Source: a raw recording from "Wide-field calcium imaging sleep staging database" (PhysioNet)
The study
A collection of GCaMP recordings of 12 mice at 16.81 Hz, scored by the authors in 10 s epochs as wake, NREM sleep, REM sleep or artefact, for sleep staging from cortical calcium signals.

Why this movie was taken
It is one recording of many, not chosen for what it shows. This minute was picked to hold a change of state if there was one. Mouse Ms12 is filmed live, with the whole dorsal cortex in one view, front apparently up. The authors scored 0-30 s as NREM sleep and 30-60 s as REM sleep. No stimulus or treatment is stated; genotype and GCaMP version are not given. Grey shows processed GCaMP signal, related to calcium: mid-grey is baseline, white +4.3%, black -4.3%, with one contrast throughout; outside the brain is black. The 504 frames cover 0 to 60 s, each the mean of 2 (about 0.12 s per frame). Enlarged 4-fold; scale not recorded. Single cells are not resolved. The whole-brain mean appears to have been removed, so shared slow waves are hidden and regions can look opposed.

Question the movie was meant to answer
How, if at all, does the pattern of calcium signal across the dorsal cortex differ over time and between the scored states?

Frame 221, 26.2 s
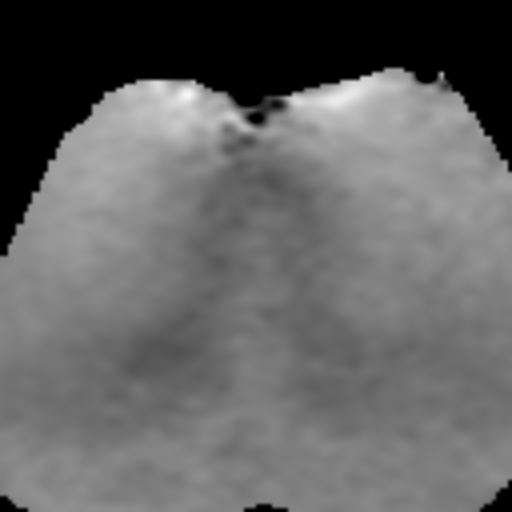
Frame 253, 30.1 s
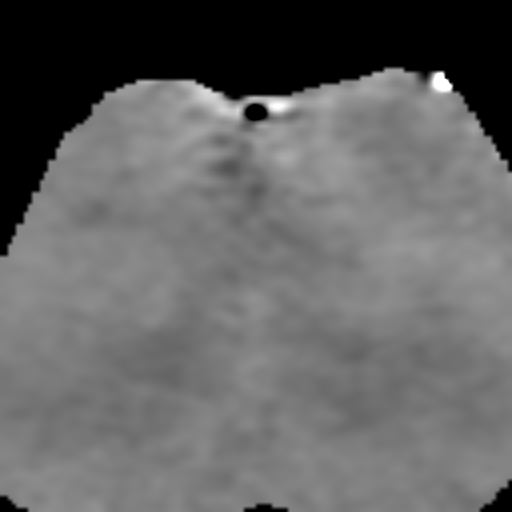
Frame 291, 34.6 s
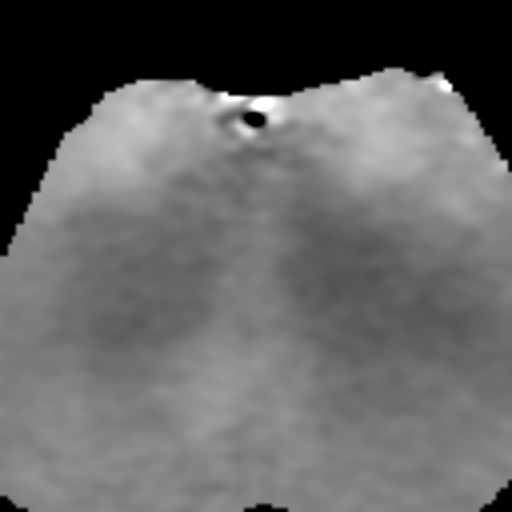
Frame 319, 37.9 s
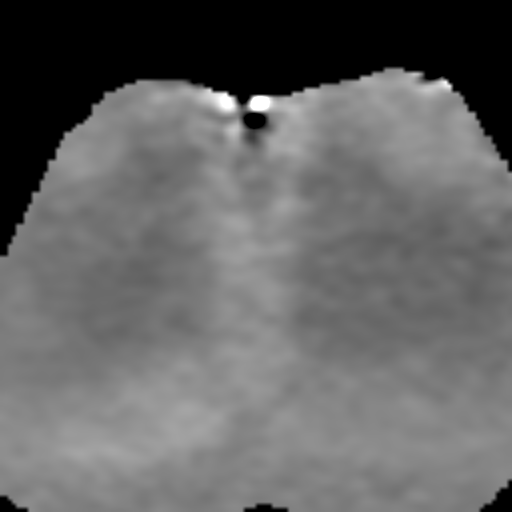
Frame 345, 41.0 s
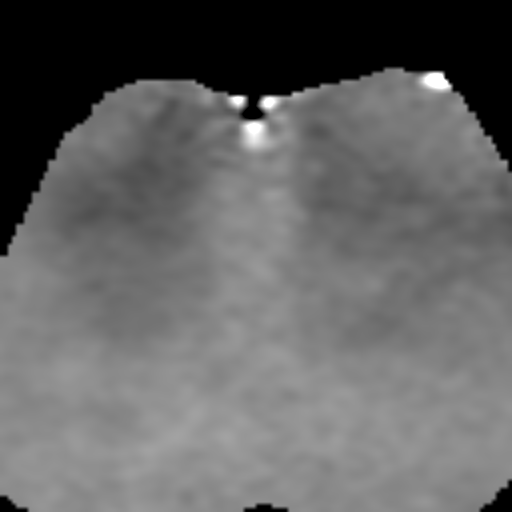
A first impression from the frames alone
Posterior cortex leaves the NREM tempo at the scored boundary while lateral frontal cortex keeps pulsing for about 7 s. Posterior fast fluctuations (faster than about 0.6 Hz) fall to roughly a third of their NREM variance from the first scored REM epoch, and frontal ones only to a little over half (notes and summary). The frames at 32.4, 34.1, 34.6 and 37.6 s still show a NREM-like bilateral frontal excess beside an already steadier somatosensory trough and raised medial posterior cortex. Tempo and map therefore change at different times, and different areas change at different times. Inference: cortex may enter REM area by area, back before front, giving several seconds of mixed state that a single 10 s score cannot represent. Against this, mean removal can move variance between regions, fast posterior fluctuations are also small in wake, and the true transition may not fall at 30 s.

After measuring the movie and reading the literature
Front of cortex may settle into REM last
In the one transition available (one mouse), fast calcium fluctuations faded in front and back cortex together several seconds before the scored start of REM sleep, and for about the next eight seconds after the score change the side-front cortex was more active than the back.

First, what could not be tested. The claim needs repeated NREM-to-REM transitions, un-regressed signal and regional EEG. There is 1 of 1 transition here, in one mouse; no other available movie has one. The order between areas and its cause are therefore untested.

The claim is that posterior cortex leaves NREM tempo at the scored boundary (30 s) while lateral frontal cortex keeps pulsing for about 7 s. The measurements contradict that timing. The large front-back fluctuation of NREM fades in both regions together: in 0.5-2 Hz frontal changes at 22.1 s and posterior at 23.3 s. By 25-30 s both retain about a tenth of their NREM excess over REM, and at 23-30 s both lie below every equal earlier NREM window.

What survives is a difference at 30-38 s. Frontal retains 0.53 and posterior 0.16 of its NREM excess; the difference holds with local references and, bilaterally, in 5 of 5 bands, but in the right hemisphere alone in 2 of 5. Frontal variance, 0.047, exceeds every real 8 s REM window here (0.024) and in the same mouse's other REM movie (0.026). At about 38 s it falls and the mean map flips from frontal-high to medial- and posterior-high.

Several results weaken it. Two pulses carry much of the frontal activity and one is shared by posterior cortex. Without them, 2.2% of matched REM surrogates are as high. The rise from 25-30 to 30-38 s is matched by the largest rises within stationary NREM or REM, and its interval includes no change in 2 of 5 bands. Frontal change points jump between 22 and 38 s, and posterior ones reach 35 s in faster bands.

Could processing make it? Removal of the whole-field mean makes front and back opposed (r = -0.80). Local differences exclude a uniform subtraction as the sole source, not regression with unequal gains. Averaging two frames and enlargement do not select a region. Choosing a minute with a state change, and windows after seeing the traces, inflate confidence.

A brief mixed state is plausible, probability about 0.4. It would be familiar: mouse LFP recordings show transitions up to 20 s apart and REM with fronto-lateral slow waves (PMC6769075); widefield calcium shows REM-like occipital patterns building over 20 s before REM; blood volume rises back to front. The source paper was not found. What is left as new is one calcium example with a joint early fall followed by frontal-predominant activity, needing many transitions to mean anything general.

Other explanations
1. Waning NREM with a last burst of slow waves in a cortex changing as a whole, strongest frontally. For: two pulses, one shared; a 5 s to 8 s rise of this size occurs in stationary data. Against: bilateral front-back difference and F above REM. About 0.35.
2. Mean removal moving variance between regions. For: r = -0.80, fixed frame mean. Against: local differences keep the effect. Pixelwise regression with unequal gains is not excluded. About 0.1.
3. One sharp whole-cortex switch merely mis-scored by 10 s epochs. Against: simultaneous-step surrogates give change-point differences of only [-2.3, 2.1] s against about 12 s in 0.6-4 Hz. For: 0.5-2 Hz gives about 1 s. About 0.1.
4. Haemodynamic residue or rim motion. For: blood volume rises back to front at REM entry. Against: rim spot uncorrelated with F (r -0.14 to 0.15); published vascular change is slow. Haemodynamics were not measured. About 0.05 for fast variance; may shape the mean map.

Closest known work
Nearest: PMC6769075 (Soltani et al. 2019; opened). 14 cortical LFP sites in mice: transitions not simultaneous, delays up to 20 s even between close sites; the caption of its Figure 6B describes REM with clear slow waves at two fronto-laterally located electrodes; REM commoner in visual and retrosplenial sites. Same: fronto-lateral NREM-like with posterior REM-like cortex. Differs: LFP, and no fixed order at REM onset in the passages read.
PMC9653484 (Wang et al. 2022; opened): widefield calcium; REM-like occipital pattern increases over the 20 s before REM (15 recordings, 5 mice). Differs: pattern occurrence, not regional fast variance.
PMC13408869 (2026; opened in part): blood volume rises first in retrosplenial cortex, about 15 s later anteriorly. Differs: vascular, slow.
PMC13357931 (2025; opened in part): intermediate/asynchronous REM, hippocampal theta with NREM-like cortex.
PMC9636919 (2022; opened in part): reviews non-simultaneous states between cortical areas in rodents.
PMC7567828 (2020; opened in part): spindles peak in the 25 s before REM.
PMC7758068 (opened in part): NREM-REM haemodynamics; not regional.
Left as new: only the calcium timing detail in one transition (joint early fall, then frontal-predominant activity).

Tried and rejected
Repeated frames (none). Rim contamination (uncorrelated). Mean removal as sole cause (local differences; unequal gains not excluded). One simultaneous step in 0.6-4 Hz (surrogates), though 0.5-2 Hz is compatible. Strict back-then-front order. F/P ratio as a mixed-state marker (stays high in REM). The frontal return as a secure separate event (bands and stationary controls).

